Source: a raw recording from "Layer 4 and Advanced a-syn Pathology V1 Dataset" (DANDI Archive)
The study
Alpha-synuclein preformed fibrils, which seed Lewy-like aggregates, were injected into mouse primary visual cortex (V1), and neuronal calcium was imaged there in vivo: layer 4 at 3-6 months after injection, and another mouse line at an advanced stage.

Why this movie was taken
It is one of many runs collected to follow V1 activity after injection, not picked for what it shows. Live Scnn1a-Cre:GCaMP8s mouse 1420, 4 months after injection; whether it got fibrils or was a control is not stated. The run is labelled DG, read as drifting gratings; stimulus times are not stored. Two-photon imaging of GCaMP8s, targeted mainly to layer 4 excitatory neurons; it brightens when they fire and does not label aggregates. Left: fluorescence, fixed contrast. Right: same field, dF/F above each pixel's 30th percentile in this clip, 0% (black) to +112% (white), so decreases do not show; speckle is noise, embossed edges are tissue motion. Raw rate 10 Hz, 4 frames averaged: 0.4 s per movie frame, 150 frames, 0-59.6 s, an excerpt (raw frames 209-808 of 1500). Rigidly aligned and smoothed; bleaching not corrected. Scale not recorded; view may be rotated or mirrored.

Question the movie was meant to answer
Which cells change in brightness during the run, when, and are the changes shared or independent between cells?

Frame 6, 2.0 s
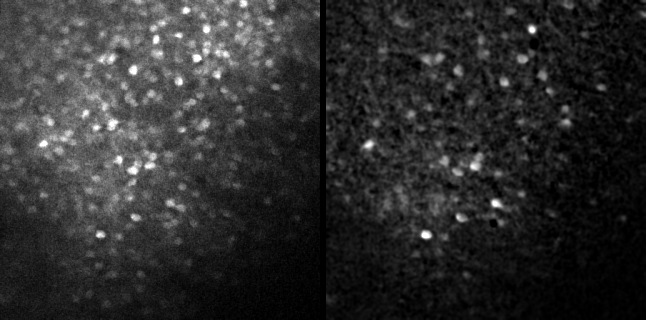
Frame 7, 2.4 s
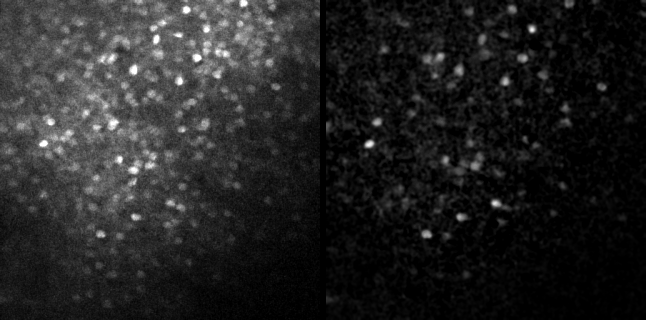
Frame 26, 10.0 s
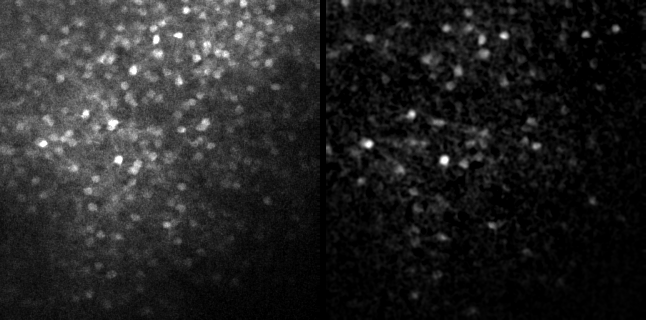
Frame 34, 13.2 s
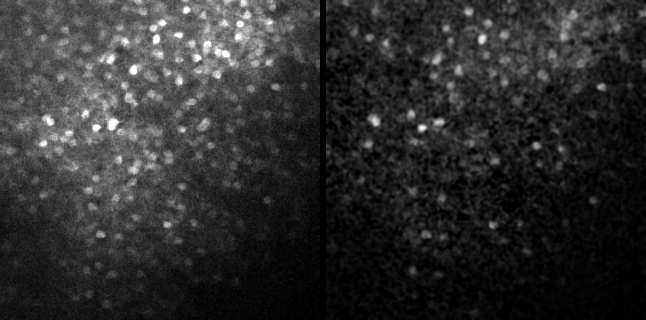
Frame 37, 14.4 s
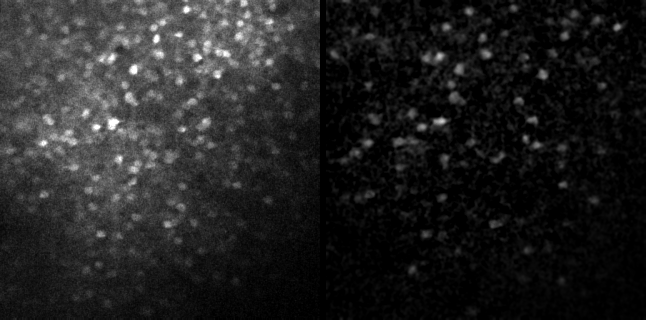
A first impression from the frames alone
A multi-cell ensemble seen at 1.6-2.0 s reappears at about 34.0 s, eight 4 s cycles later. Seen: at least six somata raised in dF/F at 1.6-2.0 s and at 34.0 s occupy the same positions. They include the lower-left neuron, widely separated central and lower cells, and two upper cells. Several of the central members are also raised at 18.4 s, about 16 s from each, together with the upper right-hand neuron that is raised at 34.0 s as well. The notes treated these as unrelated recruitments. Established: opposite drift directions share one orientation, so an ordered eight-direction sequence at 4 s per step would repeat an orientation every 16 s and a direction every 32 s. Inference: part of the apparent cell-by-cell independence may come from a stimulus sequence not yet decoded. Against a strict repeat, other frames 32 s apart (for example 4.8 and 37.2 s) match poorly, and some central members are also raised at 22.0 s.

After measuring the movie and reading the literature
Same V1 cells return together after 32 seconds
In a mouse watching what are probably moving stripes, 13 of the 37 visual-cortex cells that were bright at about 2 seconds were bright again at 34 seconds, and a weak 32-second repeat, visible only by pooling five stimulation movies and absent from the one movie without stimulation, suggests that a fixed list of eight pictures was being shown.

What could not be tested comes first: there is no stimulus log and only 60 s of each 150 s run, so the cause of the repeat is inferred.

Neurons in layer 4 of visual cortex prefer particular stripe orientations and directions, so a stimulus shown twice should recruit many of the same cells twice. In this movie 37 of 209 cells were raised at 1.6-2.0 s and 20 at 33.6-34.0 s; 13 were the same, against 3.5 expected. Counting only onsets of brightening, the two moments are the best match among all well-separated frames (r 0.60), whatever the neuropil correction. As a hand-picked best pair it only just passes the strictest shuffle, and 24 of the 37 cells did not return. Slow drift cannot have produced it, because the two moments lie in opposite slow states. The resemblance at 18.4 s is present but no stronger than that at 22 s.

The wider claim rests on pooling. All five grating runs pulse about every 4 s; the spontaneous run does not. Similarity at eight pulses, 32 s, is raised in 5 of 5 grating movies from three mice (23 of 30 cycle pairs above the median) and in 2 of 6 pairs in the single spontaneous movie. Pooled p is 0.0002, and 0.0003 without the movie where it was noticed; removing any one movie leaves z at 3.3-3.7. Single movies are weak: 2 of 5 reach p 0.05, this movie falls to 0.13 when its worst-motion frames are blanked, and a coarser response measure shows the effect in 1 of 5.

The first reader's ordered eight-direction rotation should also repeat at 16 s. It does not (combined z -0.2). In simulations on the spontaneous recording, a rotation with orientation-tuned cells gave 16 s scores of 3.7 or more in 95% of runs, and random order within blocks gave no 32 s score as high as observed. A rotation seen by purely direction-selective cells would also lack the 16 s repeat and is not excluded. Similarity is raised at 12 and 44 s, which hints at a fixed non-rotating order, but I noticed these lags afterwards, 44 s is carried by this movie, and the matching 20 s excess is missing.

The record states no order and I did not find the source paper. Repeated gratings re-evoking similar population patterns are well known (PMC4040453), and fixed grating orders are routine. This is most likely ordinary stimulus-locked activity (about 70%). What is left is practical: some apparent independence between cells is probably stimulus selectivity, and the schedule may be recoverable from full runs. Nothing here bears on fibrils.

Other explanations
(a) Orderly eight-direction rotation with orientation-tuned cells: predicts 16 s as well as 32 s. Simulated at matched strength with opposite-direction responses at half strength, the five-movie 16 s score was 4.6 (5-95%: 3.7-5.4), never as low as the observed -0.2 (40 simulations). In this form under 5%.
(b) The same rotation with purely direction-selective cells: NOT excluded, since simulated 16 s scores reach -0.2 or lower in 15-42% of runs. It does not explain the 12 s excess. About 15%.
(c) Random order within eight-stimulus blocks: simulated five-movie 32 s score -0.4 to -0.3, never as high as 3.86 in 80 runs. About 3%; only weak response strengths were simulated.
(d) Internally generated ensemble or post-hoc pick: possible for the one pair (r 0.60 against 95th percentile 0.59) but not for a shared lag in 4 other movies. About 10%.
(e) Motion, focus or neuropil: below 4%. Motion traces show no 32 s recurrence in any DG movie (-0.19 to 0.02); neuropil weight does not matter for the pair. Main's pooled 32 s score does weaken without its worst frames.
(f) Slow state or focus drift: real but puts 2 s and 34 s in opposite states.
(g) Arousal or running: not measured.
(h) Fibril effect: not testable, injection status unknown.

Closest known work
Nearest: PMC4040453 (Montijn 2014; opened, passages): 10 repetitions of 8 grating directions, two-photon V1, direction decoded by template matching of population patterns. Same: a repeated grating re-evokes a similar population pattern, unreliably. Differs: stimulus known, OGB, light anaesthesia, 8 s trials. Left as new: only that this archive's unlabelled runs show a 32 s repeat.
PMC8397766 (2021; opened, passages): 12 directions in fixed order, 8 repeats, 2 s grating + 4 s gray; stable responses. Same: fixed-order repeats. Differs: 72 s cycle, Emx1 line.
PMC6971207 (2020; opened, passages): Scnn1a layer 4 GCaMP6f endoscopy; 8 directions, pseudo-random, 3 s + 5 s. Same cell class; different order.
PMC9981605 (2023; opened, passages): random and rotating grating sequences at 4 Hz; both orders are used.
PMC8643497 (2021; opened, passages): alpha-synuclein fibrils, cortical calcium imaging of spontaneous and whisking activity; no gratings in the passages read.
PMC11785254 (keyword search inside the paper only): no match for visual cortex, Scnn1a, grating or two-photon.
PMC7092962 (abstract only): V1 visual responsiveness rises towards layer 4.

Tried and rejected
Raw population-vector correlation by lag: dominated by slow state blocks. Peak-minus-trough per cycle: lag-8 p 0.11, 0.26, 0.83, 0.007, 0.51 in the five DG movies; it also gave a nominal lag-11 p 0.013 in the spontaneous movie and a combined 16+32 s p 0.05 in main. The onset measure was adopted after this, so its p values are not pre-specified. Frame-level contrast of 16+32 s against other lags: onset p 0.027 in main, 0.09-0.17 in the four others, 0.74 spontaneous. High-pass version: lag-8 p<0.05 in 4 of 5 DG, but its shuffle null is biased in favour of lags above 1, so not used; it also gave main a 16 s p of 0.007. Registration to the same mouse's other sessions gave weak peaks (0.07-0.08) at implausible shifts, so no cells matched across days.
Processing of raw data: 4-frame averaging makes a 4 s cycle exactly 10 movie frames but cannot make different cells recur at 32 s. The 30th-percentile display baseline was not used for traces. The 60 s excerpt leaves six lag-8 pairs per movie and is the main limit. A single optical plane with possible out-of-focus light could blur cells, not time the repeat.

